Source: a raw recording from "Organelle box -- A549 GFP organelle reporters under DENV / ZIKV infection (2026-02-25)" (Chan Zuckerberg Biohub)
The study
Live human lung adenocarcinoma A549 cells, each well carrying one GFP-tagged organelle marker, were imaged in 3D every 6 h on a spinning-disk confocal, in two uninfected wells, a Dengue-infected well and a Zika-infected well.

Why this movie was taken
It is one field of uninfected control well A5, one of 16 control fields with this marker (wells A5 and B5), for comparison with infected wells C5 (Dengue) and D5 (Zika). Left panel: GFP-tagged GOLGA2, a Golgi apparatus marker, as a maximum projection that may not span the cells' whole depth, shown at gamma 0.7 with fixed contrast; the brightest parts can saturate. Only a minority of cells on the plate appear to carry the tag. Right panel: label-free phase of the same field, one plane. Scale 0.352 µm per pixel. There are only 4 frames, at 0, 6, 12 and 18 h after the first, so cells can move, divide or detach unseen between them. Bleaching, drift and focus are uncorrected. Fields of one well may overlap and are not independent replicates. The field was not chosen for any event.

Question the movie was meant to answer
Without virus, what do the Golgi marker's distribution and brightness, and the cells' shape and number, look like over 18 h, and does anything change?

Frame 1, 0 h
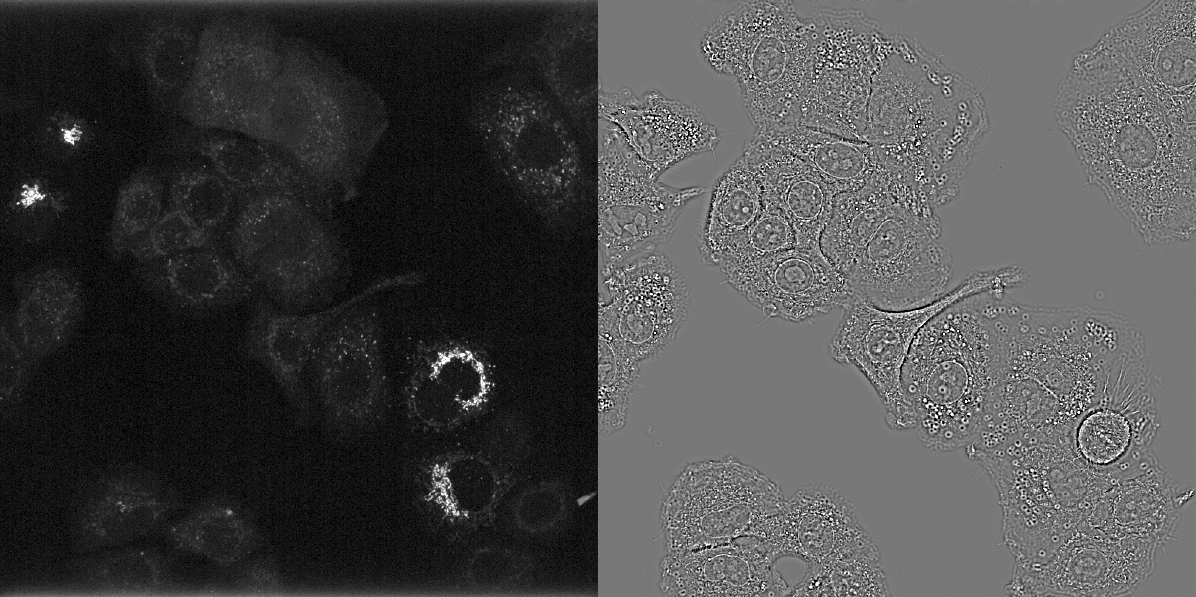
These A549 cells are epithelial-like lung carcinoma cells growing in flat islands that cover about two-thirds of the field, and the tag reports GOLGA2 (GM130), a matrix protein on the cis face of the Golgi. There it helps tether vesicles arriving from the ER and link stacks into a ribbon, which microtubules and dynein normally gather beside the nucleus. Dengue and Zika particles mature through this secretory pathway, so the virus-free wells show how much the Golgi varies on its own.

Four cells carry strong GOLGA2 signal. Two neighbours in the left-hand island hold compact, knotted clusters. In the lower-right island one cell has a broad crescent beside its single nucleus, while another appears binucleate: two nuclei lie pressed together in phase, the Golgi arcs around the free edge of one and stops where they meet, and weak GOLGA2 puncta rim the other. Its wide arc may therefore reflect two nuclei and extra centrosomes rather than ordinary spreading, though one phase plane cannot fully exclude two abutting cells. Most other cells show only haze and faint puncta, which could be weak expression or autofluorescence, so their Golgi cannot be judged.

Phase shows mostly spread cells with clear nuclei and nucleoli, many rich in granules or vesicles. One rounded cell, about 19 µm across, anchored by fine retraction fibres and crossed by a line resembling a metaphase plate, is probably in mitosis, so the population appears to be proliferating. It has no bright GOLGA2 signal of its own.

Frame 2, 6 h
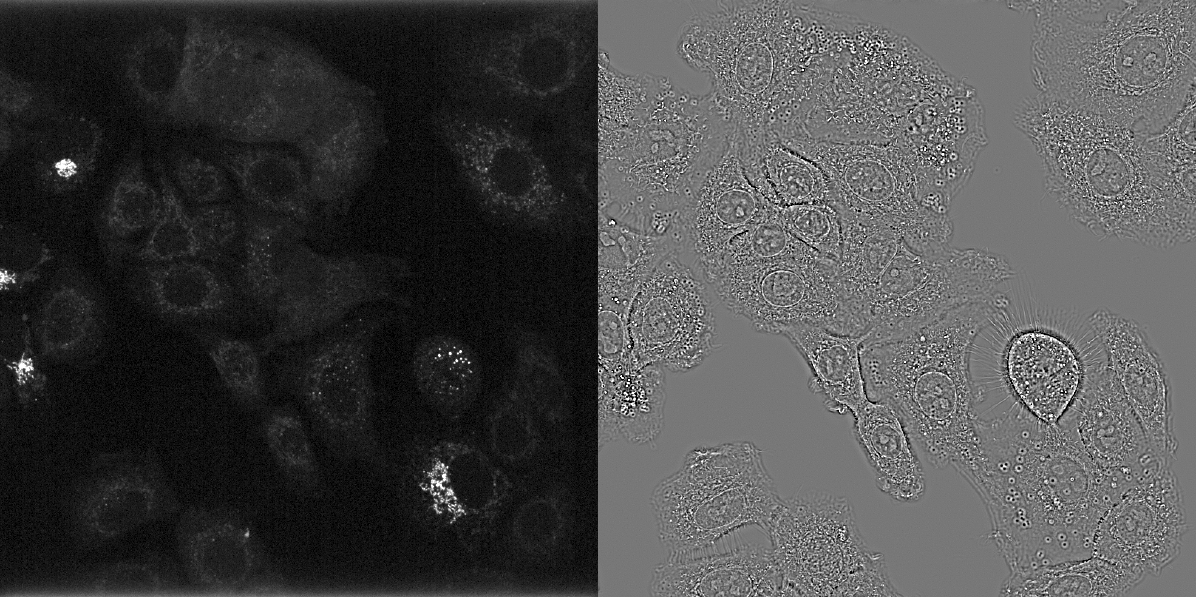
The tagged, apparently binucleate cell whose Golgi arced around one nucleus has rounded up, and its ribbon is now a scatter of separate bright GOLGA2 dots over a faint haze. Retraction fibres fan out around it, and no nuclear outline is evident inside. Both former nuclei are missing from the spread layer there, so both probably entered division in one cell, which fits its size: about 25 by 32 µm, against 19 µm for the cell rounded at 0 h. This is probably mitosis: in other mammalian cells, CDK1 phosphorylates GM130, which favours importin-α binding and blocks p115 (PMC6754406), and the ribbon breaks into vesicles and clusters that are shared between daughters. Cell death can also scatter the Golgi, but no blebbing is visible.

Its tagged neighbour keeps a juxtanuclear crescent, so dispersal is confined to one cell. The left-hand island now shows three compact Golgi instead of two; the extra one may belong to a cell that moved into view.

The earlier rounded cell is gone, with two spread, dimly labelled cells near its site that may be its daughters. The long-tailed cell appears replaced by two smaller, end-to-end cells, suggesting another division that was not captured. Cells now cover about three-quarters of the field.

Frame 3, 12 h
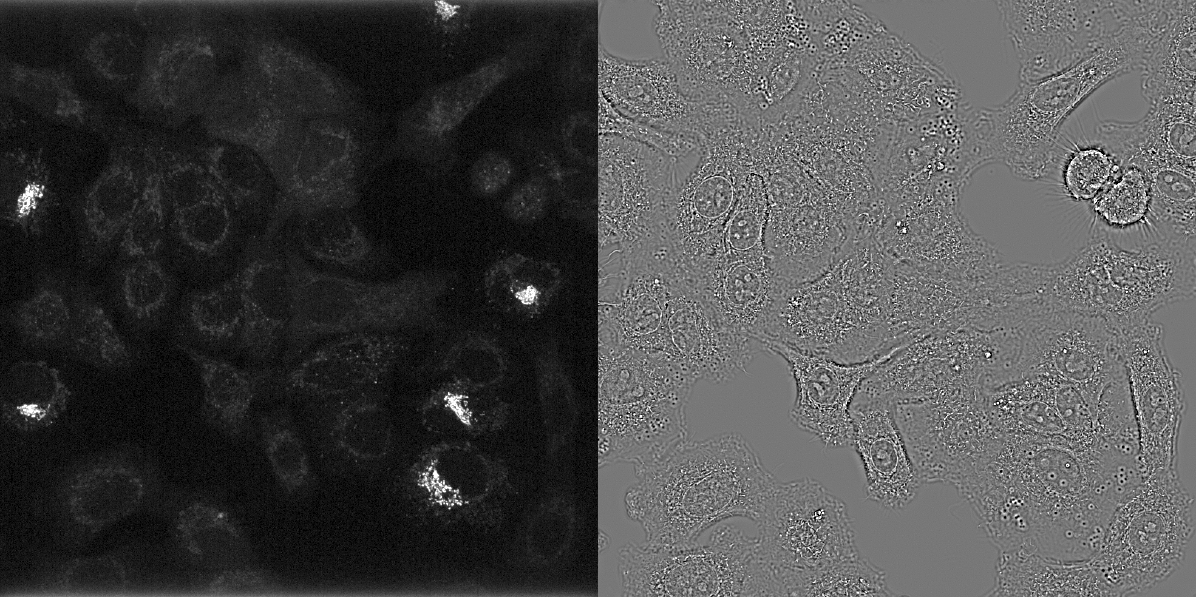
The tagged cell that had scattered its Golgi is gone, and two spread cells with a single dense GOLGA2 cluster each now lie in that region, one about 14 µm from its site and the other about 36 µm away. They are probably its daughters, which favours mitosis over death as the cause of the scatter. The division looks abnormal, however. The nearer cell's Golgi is packed between two touching nuclei, and the farther cell also appears to hold two nuclei beside one Golgi. In other cells, doubled centrosomes can make a binucleate cell divide on a multipolar spindle (PMC3208627), and incomplete multipolar division can leave binucleate products (PMC5355243); that could have happened here unseen. Alternatively the nearer cell failed to divide and the farther one moved in. Either way, the scattered Golgi seems to have been rebuilt: in other mammalian cells GM130 is dephosphorylated late in mitosis and regains p115 binding, and dynein gathers the new stacks near the centrosome. The neighbour keeps its broad juxtanuclear Golgi.

On the upper right, two rounded cells pressed together and anchored by retraction fibres are probably finishing cytokinesis. Their GOLGA2 signal is only faint haze, so their Golgi cannot be judged.

The left-hand island shows two bright Golgi instead of three, and another appears at the top edge, probably through migration. Spreading and added cells now cover nearly nine-tenths of the field.

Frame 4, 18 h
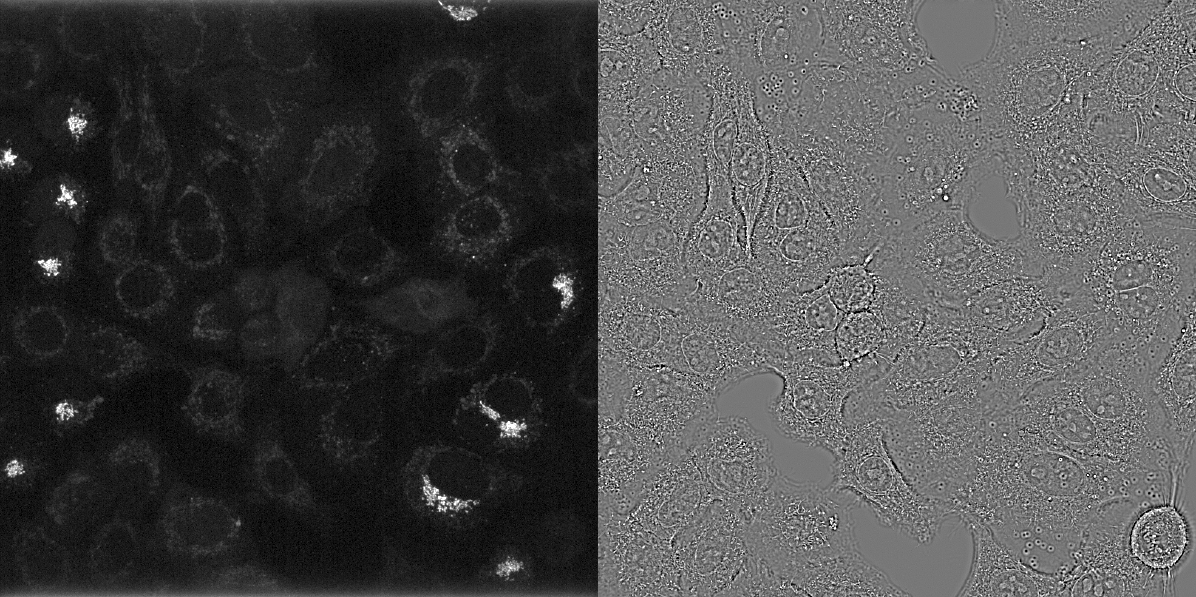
The monolayer is now nearly closed, covering about 97% of the field, and the Golgi rebuilt after the presumed division still serve paired nuclei. In the farther presumed daughter two nuclei are now plain in phase, pressed flat against each other, with one curved GOLGA2 band along their shared margin. In the nearer one a thin strip runs between its two nuclei to a dense patch at the end of the cleft, so both cells look binucleate and each gathers essentially one Golgi. This supports a shared origin in the binucleate cell, with separation into single-nucleus cells left incomplete. Their neighbour keeps its broad crescent, so this form seems stable in that cell rather than an early step of dispersal.

The left-hand side now holds six compact GOLGA2 clusters instead of two. One division each could give at most four, so some tagged cells probably migrated in or switched on stronger expression; the 6 h gap hides which.

The rounded pair at the upper right is gone and spread cells occupy its site, fitting completed cytokinesis. A new pair of small, ruffle-edged rounded cells, each about 15 µm across, lies pressed together in the middle of the layer, probably just divided; they show only diffuse signal. A newly rounded cell at the lower right, held by retraction fibres, is probably in mitosis, but also lacks bright GOLGA2 signal. Uninfected Golgi thus vary with cell cycle, shape and nuclear number, without lasting field-wide dispersal.

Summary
GOLGA2 (GM130), a cis-Golgi matrix protein, marks a Golgi that these A549 cells gather beside the nucleus and appear to take apart and rebuild around division. At 0 h the tagged cells hold either compact clusters or broad perinuclear Golgi, and the broadest arcs around one nucleus of an apparently binucleate cell. By 6 h that cell has rounded up unusually large, and its GOLGA2 is scattered dots. By 12 h two spread cells with dense Golgi lie in the region, about 14 and 36 µm from its site. Both appear to have two nuclei sharing one Golgi, clearest at 18 h, so it probably divided without producing only single-nucleus daughters. In other mammalian cells, CDK1 phosphorylation of GM130 helps break up the ribbon (PMC6754406), and dephosphorylation and dynein transport help restore it. The single-nucleus neighbour keeps its crescent throughout. Rounded, mitosis-like cells at 0, 6, 12 and 18 h, including apparent late-division pairs at 12 and 18 h, suggest ongoing proliferation. Together with spreading and migration, this raises cell cover from about 65% to 77, 88 and 97% of the field.

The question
The movie answers it partly. Without virus, GOLGA2 stays mainly juxtanuclear, compact or crescent-shaped, in strongly tagged cells; the only clear scatter is in one rounded cell at 6 h, and it appears reversed by 12 h. Cells remain mostly flat, and the layer grows denser from 0 to 18 h. Strongly tagged cells rise from four at 0 h to about eleven at 18 h, including cells at the top and bottom edges, but division, entry and changed expression cannot be separated. No lasting change in brightness is obvious, although saturation, focus and bleaching prevent measurement. Six-hour gaps hide each division, and one field cannot define the control range or a viral effect. Binucleate cells occur without virus here and in a field of the other control well, so broad Golgi around paired nuclei is not by itself a sign of infection.

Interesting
1. One binucleate tagged cell seems to have given two binucleate cells, each with a single Golgi. Multipolar spindles with incomplete cytokinesis could explain this: binucleate lung carcinoma H1299 cells often divide multipolarly (PMC3208627), and incomplete multipolar mitosis can yield binucleate cells (PMC5355243). A failed division plus a tagged newcomer could also explain it. Confidence is fairly high that nuclei are paired at 18 h, low to moderate in the lineage. Imaging every 5 to 10 minutes with chromatin, membrane and centrosome markers would decide, and would show whether Golgi shape follows nuclear number.

2. Strongly tagged cells on the left rose from two to six between 12 and 18 h, and their Golgi were similarly compact. They could be a migrating clone, or tag expression could switch on. Confidence in the increase is high, in either cause low. Wider, faster imaging with lineage tracking would decide.

3. Some spread cells contain conspicuous round vesicles, clearest along the upper island and present at all four times. They could be lamellar bodies, lipid droplets or endosomes, since A549 cells resemble alveolar type II cells. Identity is uncertain; ABCA3, neutral-lipid and LysoTracker labelling would test it.

